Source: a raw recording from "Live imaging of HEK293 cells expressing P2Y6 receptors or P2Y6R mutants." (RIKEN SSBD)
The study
It concerns P2Y6, a Gq-coupled receptor for UDP, and its internalization in relation to redox conditions. In this series, P2Y6 mutants with one cysteine changed to serine are expressed in human HEK293 cells, one field per mutant, and treated with UDP.

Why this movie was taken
It is the C119S recording, inferred to test this mutant's signalling, not receptor location or internalization. One fluorescence channel; the dye is inferred to be a cytosolic calcium indicator, brighter with more calcium (probably Fura-2 at 340 nm, not a ratio). Which cells carry the receptor is unknown. 49 frames, 10 s apart (archive value), 0 to 8 min. UDP dose and timing are not recorded; addition at about 3 min (frames 18-19) is inferred. Left: fluorescence in grey. Right: the same field as smoothed, background-subtracted dF/F against frames 8-17: dark grey no change, red +25%, orange +50%, yellow +75%, white +100% or more, blue -35%, light blue -70%, dim areas black. There is no bleaching or motion correction: dye fading also reads blue, and movement makes paired red and blue edges. Scale unknown; no wild-type or empty-vector recording is available.

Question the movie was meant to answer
Does fluorescence change in C119S-expressing cells around and after UDP addition, and if so, when, in which cells and for how long?

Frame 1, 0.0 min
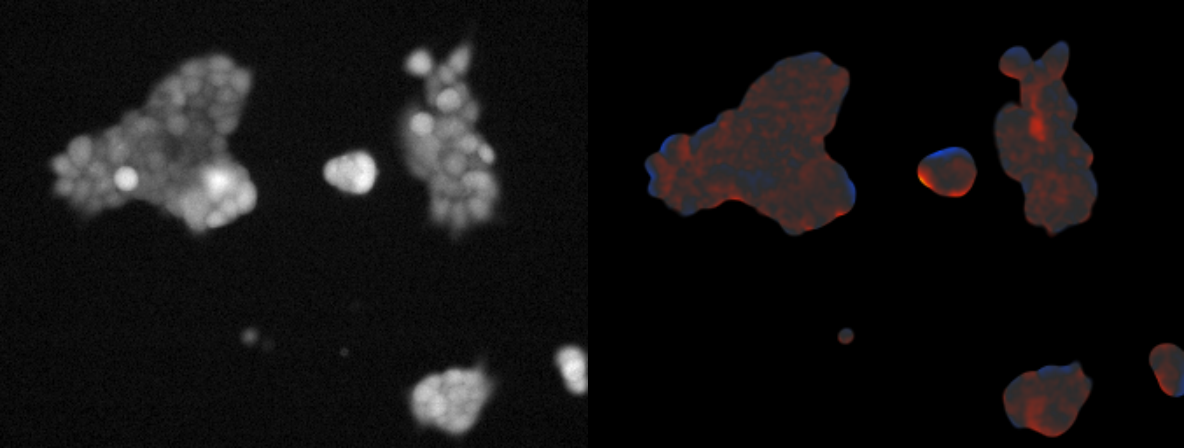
These HEK293 cells grow in compact, partly piled-up colonies and have been given P2Y6 with cysteine 119 replaced by serine, though which cells carry it is unknown. Normally, UDP binding lets P2Y6 activate Gq. Phospholipase C-beta then makes IP3, IP3 receptors release calcium from the endoplasmic reticulum, and calcium entry often prolongs the signal until pumps clear it. The experiment asks whether the mutant can still drive this chain. Losing the thiol could impair folding, surface delivery or coupling, or change nothing. The presumed cytosolic dye reports only the calcium step, not where the receptor is.

The cells appear to be near rest, before the inferred UDP addition. Most colony interiors sit close to the later baseline or about 2% above it, a diffuse excess that could be dye fading as easily as falling calcium. The small isolated cluster gains signal along one edge and loses it along the opposite one, and several other colonies show the same polarity, so most of this is slight displacement. Its strongest gain, at one end, could also contain a local calcium rise. A patch inside the narrow, elongated colony is higher than its neighbours; it may be a spontaneously active cell or one that later moves. The brightest cells may simply be thicker, rounded or more heavily loaded, so raw brightness does not rank their calcium.

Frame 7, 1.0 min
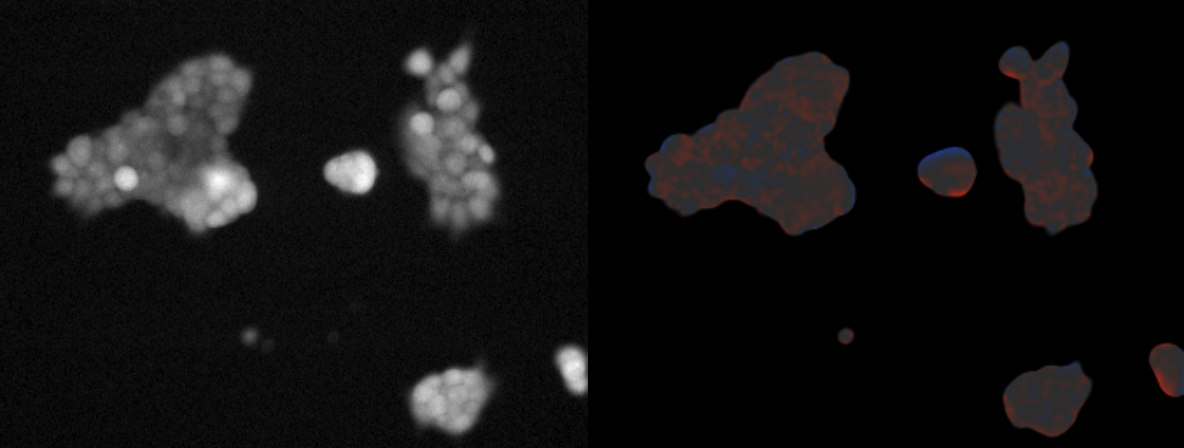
Before the inferred UDP addition, two small groups of cells probably show spontaneous calcium activity while the rest stay near baseline. A cell at one end of the isolated cluster brightens to about 25% above baseline over the first 20 s, holds until about 30 s, then falls back to baseline by 1 min. The opposite-signed rim beside it barely changes, so this end probably carries a brief calcium rise on top of the displacement, though a brief local shape change remains possible. The raised patch in the elongated colony fades within about 30 s without obvious movement, which fits the tail of a transient already under way.

Calcium pumps would give such a decline. The trigger is unknown; leaked nucleotides acting on HEK293 cells' own P2Y receptors are one guess. Neither event spreads through its colony, so neither tells us whether C119S signals. The diffuse excess shrinks gradually everywhere, which fits dye fading better than coordinated calcium clearance.

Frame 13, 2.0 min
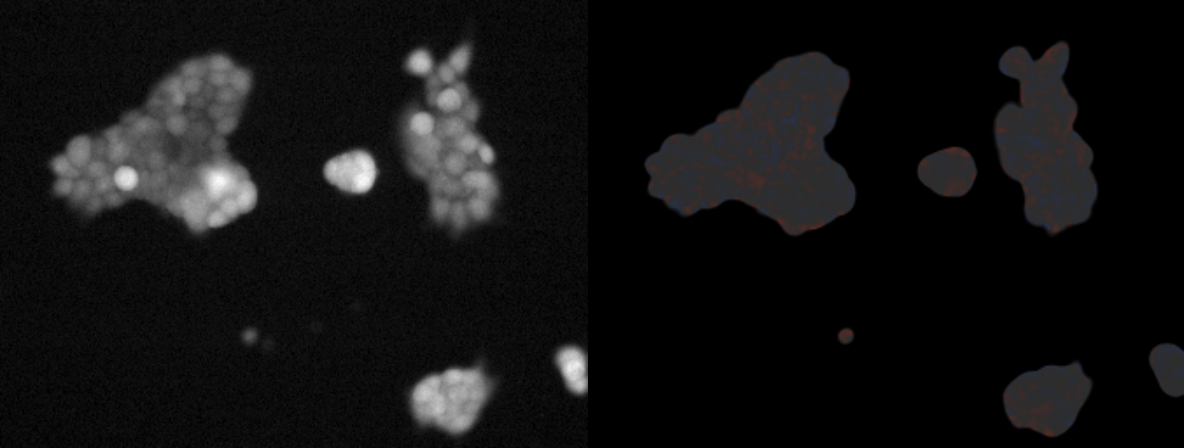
The cells stay close to rest and show no colony-wide calcium rise, so C119S signalling is still untested. The one local candidate lies in the large colony, in cells between its brightest rounded cell and its bright lobe. That patch sits slightly below baseline until about 1.5 min, returns to it, rises modestly at 1.8 min and is mostly back by 2.0 min. This could be a brief spontaneous calcium release quickly cleared by pumps, but it is weak and peaks in only one frame, so it is tentative. The surrounding cells do not follow, so there is no sign of a spreading signal. The earlier dip need not mean lower calcium: activity inside the reference period would raise that patch's own baseline.

The isolated cluster's opposed edges fade as it settles toward its reference position, which supports slow displacement there. The general flattening is partly built in, because these frames now help define the baseline.

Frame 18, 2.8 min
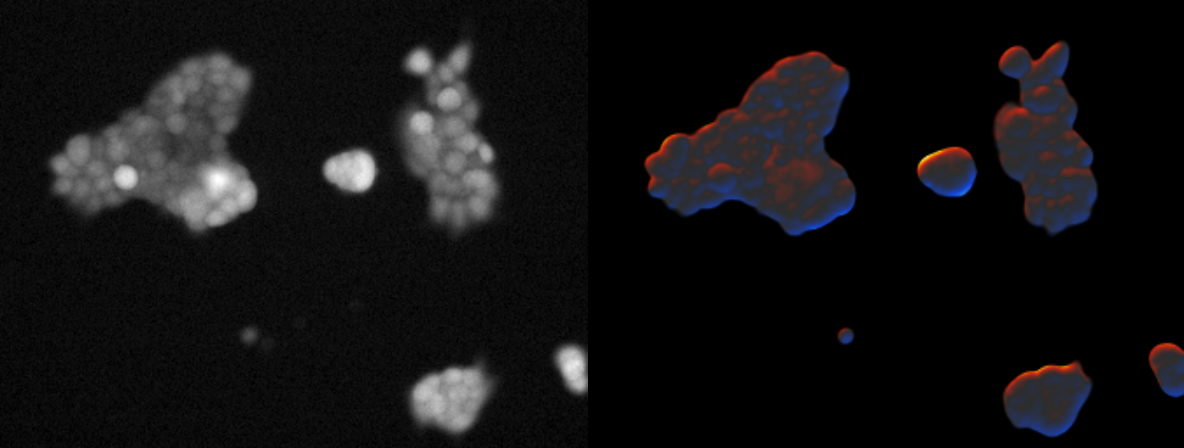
The cells show no calcium response to UDP yet; this interval is rest followed by a mechanical disturbance. Colony interiors stay near baseline until about 2.5 min. The isolated cluster, already drifting, shifts first, and by 2.8 min every separate colony, even the tiny isolated object, gains signal on one side and loses it on the opposite side. All move by a similar small step in the same direction. Unconnected HEK293 cells do not migrate in step within 10 s, so the whole field moved, probably because the bath was disturbed just before or during addition. Another mutant's field (C177S) jumps at the same recording time, which fits a shared handling step.

In the large colony, a weak patch beside the bright lobe appears at 2.7-2.8 min. Once the cells' displacement is allowed for, the patch is no longer above baseline, so the lobe's steep brightness gradient explains it and there is no sign of early calcium release. The tentative patch nearer the rounded cell flickers again at 2.2 min without lasting. A receptor-driven response should raise whole cell interiors, so C119S signalling remains unresolved.

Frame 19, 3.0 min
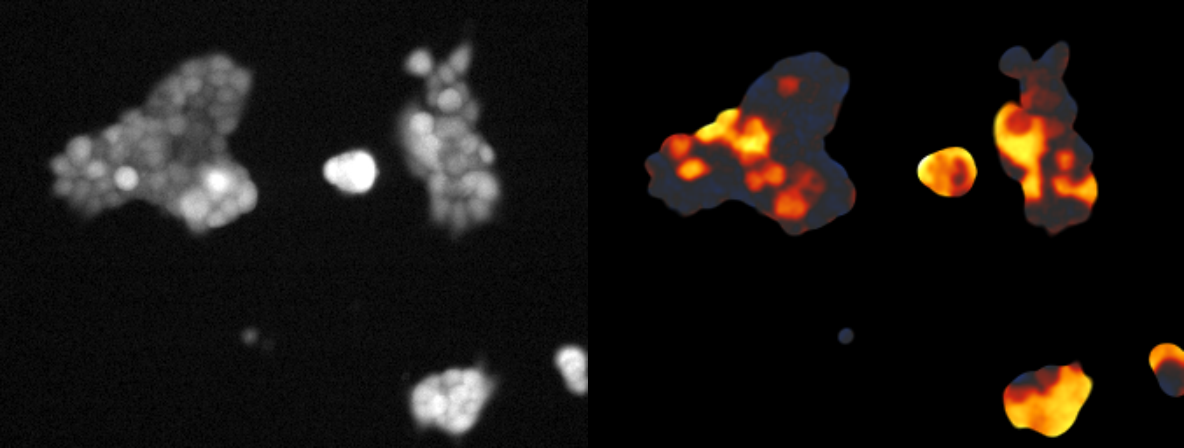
A subset of HEK293 cells abruptly raises its calcium within this one 10 s step. The cells rise as whole interiors, mostly by about a third to 60% and here and there by 75%, in every main colony including both lower clusters. The opposed edges have largely vanished, so displacement cannot explain this. Unconnected colonies starting together points to a stimulus arriving through the bath, most likely UDP. The speed fits Gq, phospholipase C-beta and IP3-driven release from the endoplasmic reticulum. If these responders carry C119S, the mutant can still couple to calcium release.

The response covers roughly a third of the cell area and is patchy: in the elongated colony, strong responders border silent cells, and nearly all of the large colony's upper arm stays at baseline. Uneven receptor expression is a probable cause, though some cells may simply lag. Native nucleotide receptors, or ATP released by the disturbance, are alternatives, but the C177S field jolts at the same time without any such rise. If those cells received the same UDP, this makes both alternatives less likely here. The weak patch beside the bright lobe at 2.8 min was displacement, so the onset lies between 2.8 and 3.0 min.

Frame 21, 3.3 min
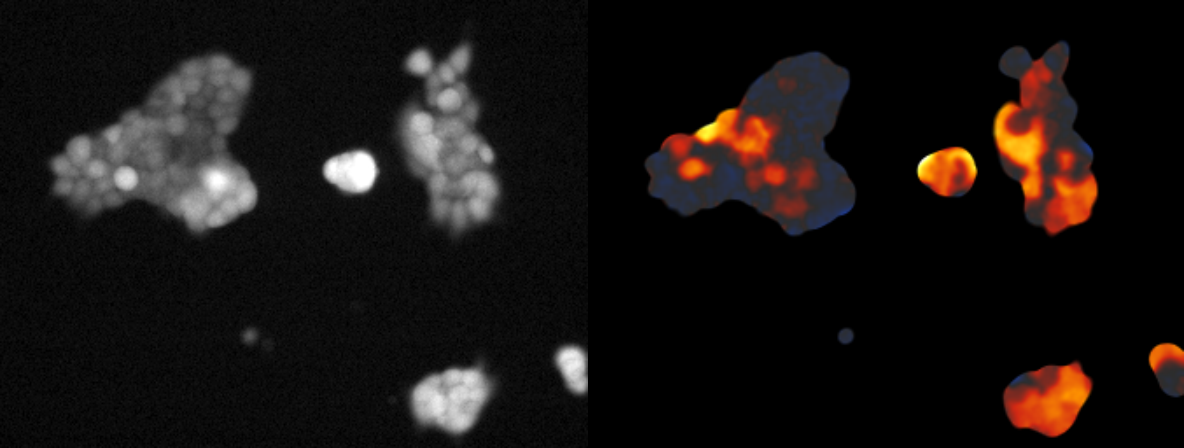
The response now splits into cells that are already clearing calcium and cells that join late. Most first responders decline within 20 s, among them the lower cluster and the lone responder in the large colony's upper arm, while the strongest cells of the elongated colony lose only about a fifth of their rise. Pumps probably outpace release as stores empty or IP3 falls, with calcium entry perhaps slowing the decline in some cells.

In the elongated colony, the neck cells peak at 3.2 min and are already falling, while its lower end, silent at 3.0 min, keeps rising through 3.3 min. Lag therefore explains some of the earlier patchiness. Fewer receptors could delay IP3 build-up; ATP or IP3 passed from neighbours is another possibility. Most of the upper arm remains silent.

Three places in the large colony, a cell on its upper margin, a cell deeper inside and one near the bright rounded cell, dip at 3.2 min and rise again at 3.3 without paired losses. They do so together, as if the shared onset had set their clocks. This fits an early calcium oscillation, though one cycle cannot establish it. The isolated cluster's uneven look is partly saturation of its brightest cells, which hides how far they rise.

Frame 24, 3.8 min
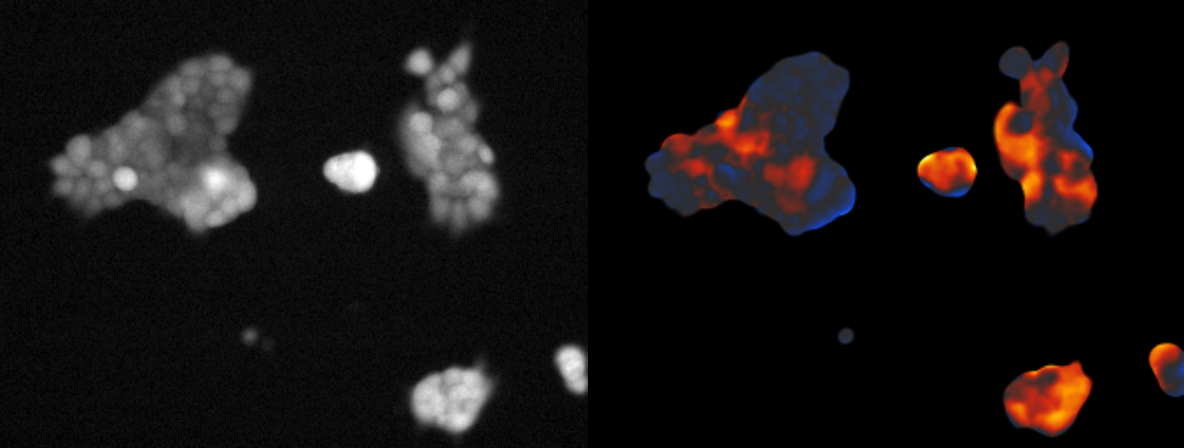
The responding cells now diverge into sustained, brief and oscillating calcium signals, and their colonies start to contract. In the elongated colony, the strongest cells keep between half and three quarters of their rise, which suits continued release or calcium entry partly balancing the pumps. Its neck cells pulse a second time at 3.7 min. At its lower end, the larger late responder drops sharply by 3.5 min while the tip cell peaks, and both are close to baseline by 3.8 min, so neighbours keep separate clocks.

In the large colony, the upper-margin cell and the cell near the bright rounded one fall at 3.5 min, rise at 3.7 and fall again at 3.8, as does a cell deeper inside. This repeat strengthens the oscillation reading; calcium feedback on IP3 receptors is a probable mechanism. A cell at the lower cluster's rim pulses in the opposite phase, high at 3.5 and 3.8 min, so lamp flicker cannot explain it. A cycle near 20 s is barely resolved by 10 s sampling, so the true period may be shorter.

Growing losses along the outer edges mark cells being drawn inward: the bright lobe has moved about a tenth of a cell diameter toward the colony's responding middle, while the tiny isolated object stays put. Calcium-driven myosin or Rho activation could do this. Most of the upper arm remains silent.

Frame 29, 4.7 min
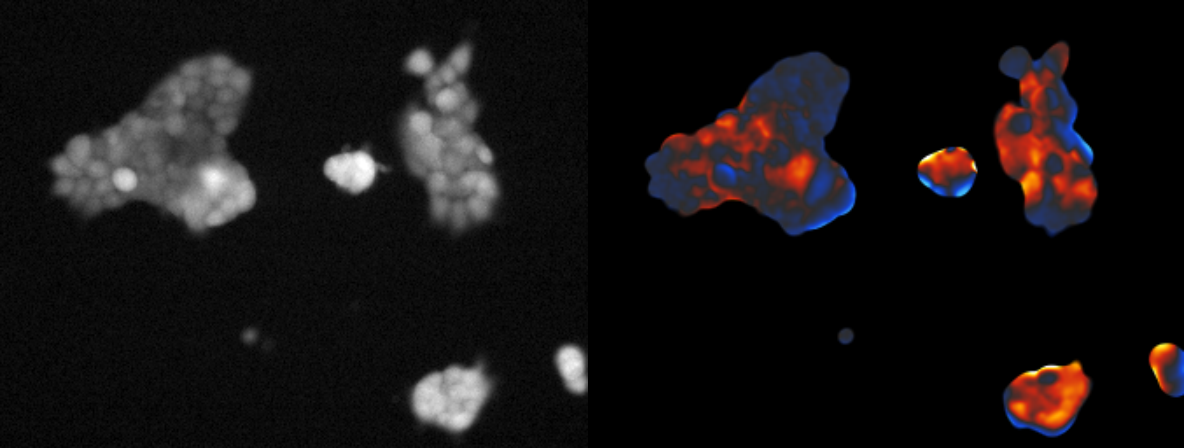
The response settles into a prolonged phase in which some cells pulse and the colonies keep contracting. In the large colony, the cell beside the bright rounded one peaks at 4.2 and 4.5 min and falls after each peak. It stays low at 4.0 min, so it does not simply alternate with every frame. At the upper margin, the notch cell stays raised with small peaks at 3.8, 4.2 and 4.5 min, whereas the adjoining margin cell and a deeper one are higher at 4.0 and 4.3. This opposed timing makes movement or lamp flicker unlikely and strengthens the oscillation reading. Each cell probably cycles IP3-driven release and pump refilling separately, though 10 s sampling may disguise the true period.

The elongated colony and lower cluster remain raised, which suits continued release or entry; the lower cluster's rim cell also pulses, and the elongated colony's neck gives a third, smaller pulse at 4.2-4.3 min, about 30 s apart from the last.

The bright lobe has now been drawn inward by about a fifth of a cell diameter; following the moving cells shows no calcium rise beside it, only displacement. From about 4.0 min the isolated cluster, whose calcium is falling, puts out buds and a thin process. Cortical contraction squeezing the cell surface is one possible cause. Most of the upper arm stays silent; its slight deficit fits dye fading.

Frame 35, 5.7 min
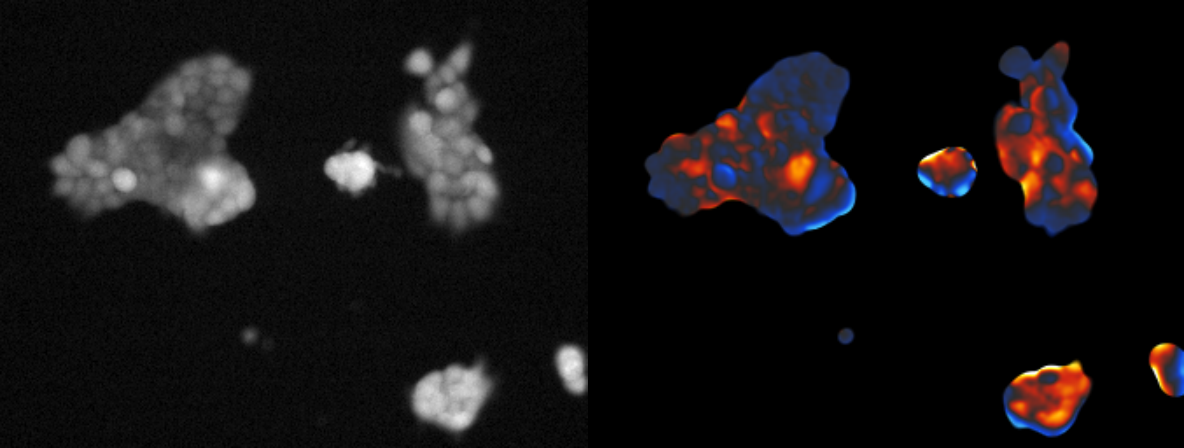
The calcium response narrows while a few cells keep pulsing: many cells in the middle of the large colony fall toward baseline by 5.0 min. The strong pulser is now the upper-margin cell next to the notch cell. After a weak rise at 4.8 min it peaks at 5.2 and 5.5 and drops to baseline at 5.3 and 5.7, so its pumps clear each release within one step. These peaks reach about 40%, suggesting that IP3 production and store refilling still support release, although 10 s sampling may hide the true period. The notch cell itself merely stays raised. The cell beside the bright rounded one peaks at 4.8 min, then swings progressively less and settles at a modest rise, probably as release and clearance come into balance. In the lower cluster the rim cell fires at 5.0, 5.3 and 5.7 min, out of step with the margin cell.

The elongated colony and lower cluster remain raised but patchier, which fits slowly waning release or entry. Receptor desensitization is possible but not measured here.

The contraction slows: the bright lobe has moved inward by about a quarter of a cell diameter, and the growing signal beside it is this movement, since the cells themselves show no rise. In the isolated cluster, buds become more conspicuous and the thin process lengthens to about one cell diameter, so shape change adds to its opposed rims.

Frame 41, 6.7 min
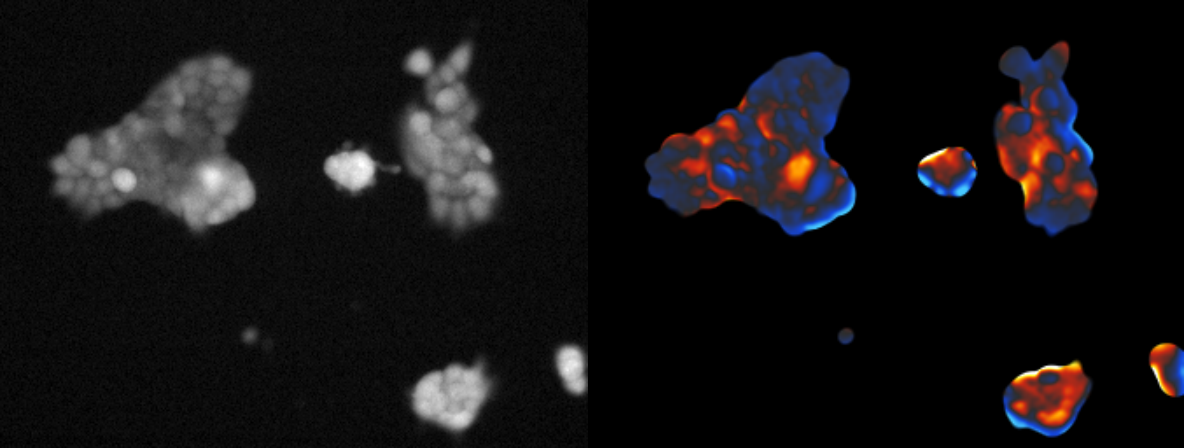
The calcium response continues mainly as a slowly waning plateau, and its most active remaining pulser misses its strong beats late in the interval. The upper-margin cell beside the notch peaks at 5.8 and 6.2 min, among its largest late pulses, falls to baseline at 6.0 and 6.3, then manages only a modest rise at 6.5 that persists at 6.7. Its peaks had come about every second frame, so a small drift in period could flatten the sampled swings without any real damping; a real pause or weaker release is the alternative. The notch cell stays modestly raised throughout.

The elongated colony and lower cluster stay raised but dim slightly, fitting continued low-level release or entry; dye fading contributes, since silent cells are now about 6% below baseline. The elongated colony's first strong responders have fallen to about a fifth of their initial rise. The patch at its centre has brightened while they dimmed, probably because contraction is piling cells there rather than because calcium is climbing. The upper arm still does not respond.

The isolated cluster becomes smoother in outline but keeps its longest projection, so shape change still confounds its rims. The bright lobe is almost stationary in its inward position, so contraction has nearly stopped there.

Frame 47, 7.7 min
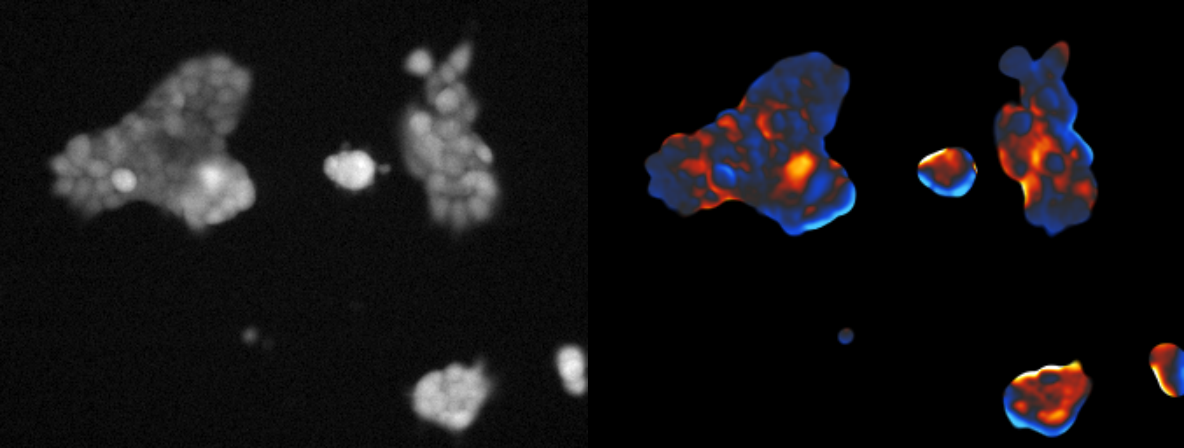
The responding cells stay on a slowly waning calcium plateau, and the margin cell beside the notch fires at least one more pulse. It is at baseline at 6.8 min, rises by nearly 30% at 7.0, is largely cleared by 7.2, then shows only weak swings. Its stores and IP3 receptors can therefore still support a clear release four minutes after onset. Strong peaks captured at 6.2 and 7.0 min but not between suggest either rarer firing or pulses missed between 10 s samples. Its neighbours do not follow strongly, so the pulse stays local.

Parts of the elongated colony and most of the lower cluster remain raised more than 4 min after onset, by roughly 10-25%, probably through continued low-level release or calcium entry, while the upper arm stays silent.

The isolated cluster shortens its long projection, whose tip thickens as it draws back, and smooths its outline, so it is retracting these processes and its rims still reflect shape change. The bright lobe keeps its inward position with its paired gain and loss, so the contraction has not relaxed.

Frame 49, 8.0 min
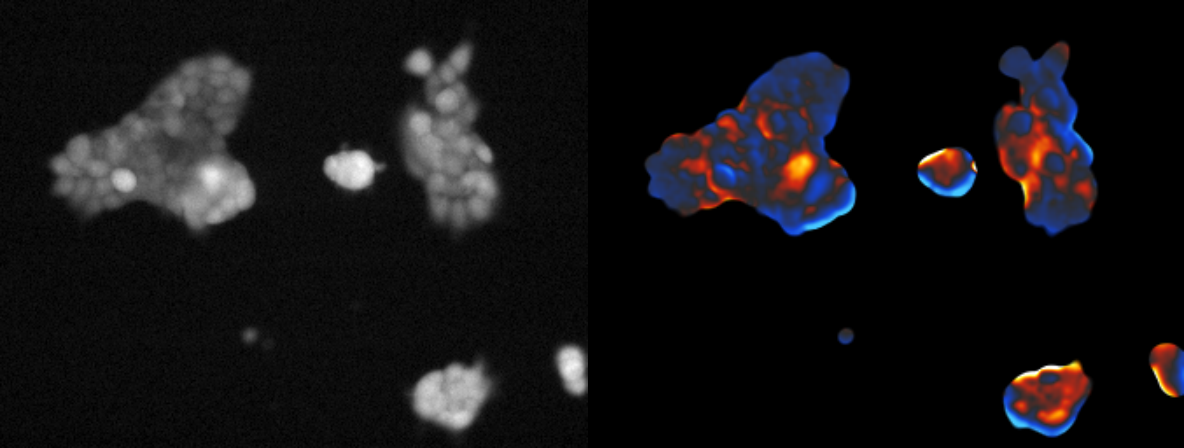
The calcium signal barely changes in these last 20 s: the remaining responders hold a low plateau, and no cell fires a new strong pulse. The margin cell beside the notch is near baseline, though a pulse between samples could be missed. Parts of the elongated colony's interior and most of the lower cluster remain above baseline 5 min after onset, while silent cells have faded by about 7%, so the full duration is not captured. The opposed gains and losses at the edges show that the contracted colonies have not relaxed.

Taken together, many cells in this C119S field rose abruptly at 3.0 min, then cleared, pulsed or stayed raised, most of the upper arm stayed silent, and responding colonies drew inward. If the inferred UDP addition and receptor expression hold, C119S probably still drives Gq-linked calcium release. The C177S field, jolted at the same time, shows no such rise or contraction, which argues against native receptors or the disturbance alone. Without wild-type or empty-vector cells, however, partial loss of function cannot be judged; receptor internalization was not measured.

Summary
In HEK293 cells, UDP-bound P2Y6 normally activates Gq and phospholipase C-beta; IP3 then releases calcium from the endoplasmic reticulum, entry can prolong the rise, and pumps clear it. Cells carrying C119S should use this chain only if the mutant still folds, reaches the surface and couples.

Until about 2.7 min most cells stayed near rest, apart from a few weak, probably spontaneous events. At 2.8 min the whole field jumped slightly. At 3.0 min many whole cells in separate colonies, about a third of the cell area, raised calcium within one 10 s step, mostly by a third to 60%. Some cleared within 20 s, and the elongated colony's lower end peaked late, at 3.3-3.5 min. Several cells of the large colony and lower cluster pulsed; the margin cell beside the notch still did so at 7.0 min. From about 3.3 min the responding colonies contracted, fastest in the next minute, and did not relax. Parts of the elongated colony and most of the lower cluster held a waning plateau to 8.0 min, while most of the large colony's upper arm never responded. The isolated cluster put out projections from about 4.0 min and had largely retracted them by 8.0.

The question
Largely answered for this field. Fluorescence clearly changes: the rise is absent at 2.8 min, where only displacement edges appear, present at 3.0 min in every main colony, and still patchy at 3.8 and 5.7 min. Individual responses last from about 20 s to at least 5 min, and the plateau outlasts the recording. The silent upper arm shows that not all cells respond.

If UDP arrived near 3 min and responders carry the receptor, C119S probably still signals through Gq. The other mutant fields help: C46S, C148S and C159S rise at the same time, whereas C177S is jolted like this field yet shows no such rise. C177 is probably the loop cysteine of the disulfide conserved in this receptor family (PMC10419011), so that receptor may be non-functional. This makes native receptors or ATP released by the disturbance unlikely explanations, provided the C177S cells received the same UDP. Dosing and receptor carriers remain unrecorded, and without wild-type cells reduced function cannot be judged.

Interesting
First, several cells start pulsing in step at 3.0, 3.3 and 3.7 min, then drift apart, while a lower-cluster cell runs in the opposite phase. This suggests that a shared onset sets cell-autonomous IP3-receptor cycles. I am confident of the pulses, but not of the apparent 20 s period; the elongated colony's neck cells pulse about every 30 s. Imaging at 1 Hz or faster, with and without a Gq inhibitor such as YM-254890, would test it.

Second, the upper arm stays silent as a block while cells beside it respond. Related cells may share low receptor expression, or their calcium machinery or dye may be poor. The silence is clear, its cause unknown. Surface-tag staining, then carbachol and ionomycin in the same field, would separate these.

Third, the colonies contract after the calcium rise: the large colony's bright lobe moves nearly a third of a cell diameter toward its responding middle. Other responding mutant fields move too, the silent C177S field hardly at all. Gq can activate RhoA through p63RhoGEF (PMC5105084), and RhoA and ROCK round HEK293 cells in response to another receptor (PMC9504244); calcium-driven myosin could add to this. The link is a correlation across five fields. ROCK and myosin inhibitors, with a membrane marker and empty-vector cells, would test it.

